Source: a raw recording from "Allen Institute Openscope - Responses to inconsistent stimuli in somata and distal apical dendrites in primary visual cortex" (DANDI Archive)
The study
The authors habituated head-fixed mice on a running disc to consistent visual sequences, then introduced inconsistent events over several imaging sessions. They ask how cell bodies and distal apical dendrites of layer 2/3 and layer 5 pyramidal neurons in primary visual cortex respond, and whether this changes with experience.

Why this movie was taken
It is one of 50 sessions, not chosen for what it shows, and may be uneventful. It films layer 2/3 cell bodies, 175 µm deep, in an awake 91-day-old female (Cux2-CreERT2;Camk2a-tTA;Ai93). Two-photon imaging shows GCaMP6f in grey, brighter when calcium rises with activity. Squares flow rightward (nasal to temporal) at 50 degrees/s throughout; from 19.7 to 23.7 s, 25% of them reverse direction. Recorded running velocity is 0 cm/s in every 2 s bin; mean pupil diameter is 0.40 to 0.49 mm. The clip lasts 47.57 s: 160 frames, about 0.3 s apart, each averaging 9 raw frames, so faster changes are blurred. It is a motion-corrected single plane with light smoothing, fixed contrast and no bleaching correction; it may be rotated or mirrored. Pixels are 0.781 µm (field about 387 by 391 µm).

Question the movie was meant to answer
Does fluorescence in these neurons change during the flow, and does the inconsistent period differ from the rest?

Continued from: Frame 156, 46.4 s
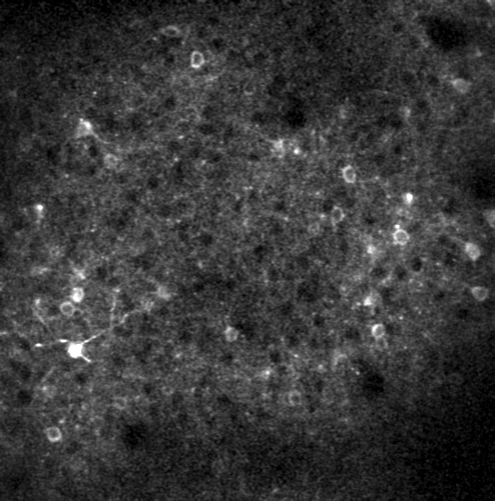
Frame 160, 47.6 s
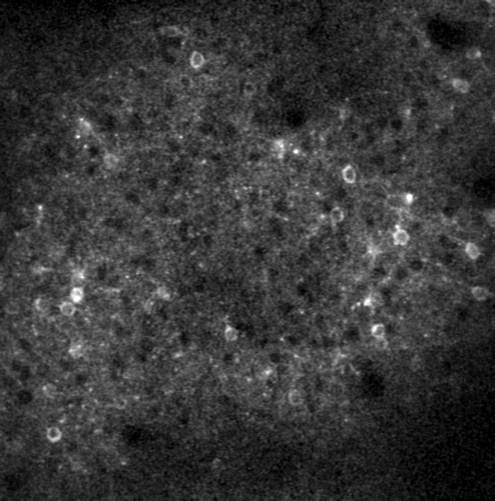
Layer 2/3 neurons end the clip as they began, passing activity among a few cells without a population-wide rise. The soma below the bright pair loses nearly all its dendritic signal by 46.7 s but stays bright itself, then fades to a faint outline by 47.6 s, again fitting faster clearance in thin branches after one strong volley. At 46.7 s a soma beside the large edge vessel lights a straight process, which is gone by 47.0 s.

The triangular body beside the star-shaped one flares at 47.0 s with a tapering process, holds through 47.3 s and is nearly lost by 47.6 s. This is probably its third burst in about 2 s, while neighbouring rings stay steady. The swelling above it, lit at 46.1 s, also doubles again at 47.3 s.

Over the clip, fluorescence changes often in individual neurons, but the inconsistent period does not stand out: about 8 transients fall in its 4 s across the 33 cell bodies and swellings followed, against about 9 in an average 4 s. One reversal cannot exclude small or cell-specific responses; repeated reversals would be needed.

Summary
Layer 2/3 pyramidal neurons combine visual drive with local and feedback input. When they spike, calcium enters and GCaMP6f brightens. In this stationary mouse, activity stayed sparse: a few cells and neurites burst again and again while many ring-shaped somata held steady, which argues against movement for most events. An edge soma flared with its dendrites at 12.9 s. The fuller cell of the bright pair peaked at 16.2 s, lighting branches up to about 100 µm from its soma. During the inconsistent flow, one ring-shaped cell burst at 21.2 s, an opposite edge soma at 21.5 and 23.0 s, and the arbor near the bright cluster at 21.8 and 22.7 s. The soma below the pair burst at 7.2, 15.9 and 17.7 s, then at 24.8, 25.7, 26.6, 29.3, 32.9, 33.8, 35.0 and 46.4 s. Dendritic signal usually vanished before somatic signal, probably because thin branches clear calcium faster and fall into noise sooner. By 47.6 s the population resembled its starting state.

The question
The movie answers this partly. Fluorescence clearly changes in individual neurons during the flow, as the 12.9, 24.8 and 35.9 s frames show against the quieter 0.0 and 47.6 s frames. The inconsistent period does not stand out: about 8 transients fell in its 4 s across 33 cell bodies and swellings followed, against about 9 (range 2 to 15) in other 4 s stretches. The ring-shaped cell at 21.2 s had its only large transient of the clip then, but several cells fired once, so chance is enough. The 24.8 s burst came 1.1 s after the reversal ended, in a cell already active in baseline. A clip from the day before, apparently of the same cells, does show many lighting within a second of reversal. There the mouse ran, its pupil was wider and the flow went the opposite way, so the cause of the difference is open. With one reversal in 0.3 s averages, small or cell-specific responses remain possible, and other work shows that feature selectivity can mimic mismatch signals [PMC8655498]. Without a no-flow period, even visual drive is unproven.

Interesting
1. The soma below the pair burst in runs: three clear bursts before 19.7 s, none during the reversal, and eight from 24.8 s. Its excitability or input may have drifted, or the flow change may have had a lasting effect. I am confident of the recurrence, but not of its cause. Traces across many reversals and matched periods without them would test this.

2. The branches near the bright cluster lit in the same pattern many times (for example 4.8, 11.4, 14.4, 22.7, 26.6, 28.4, 39.5 and 44.6 s) without an evident parent soma. A beaded neurite across the field did likewise (0.9, 5.4, 19.7, 20.6 and 29.6 s). The first is moderately likely to be one out-of-plane neuron and the second an axon. Volumetric imaging or sparse labelling could trace them.

3. Several ring-shaped somata stayed bright without obvious transients, while some faint cells burst strongly. Resting brightness may therefore reflect sensor content more than firing. I am moderately confident, because isolated spikes can be missed: in this mouse line only about 40% of single spikes were detected even in small-field recordings [PMC8060029]. Targeted cell-attached recording with calcium imaging would compare spikes with brightness directly.

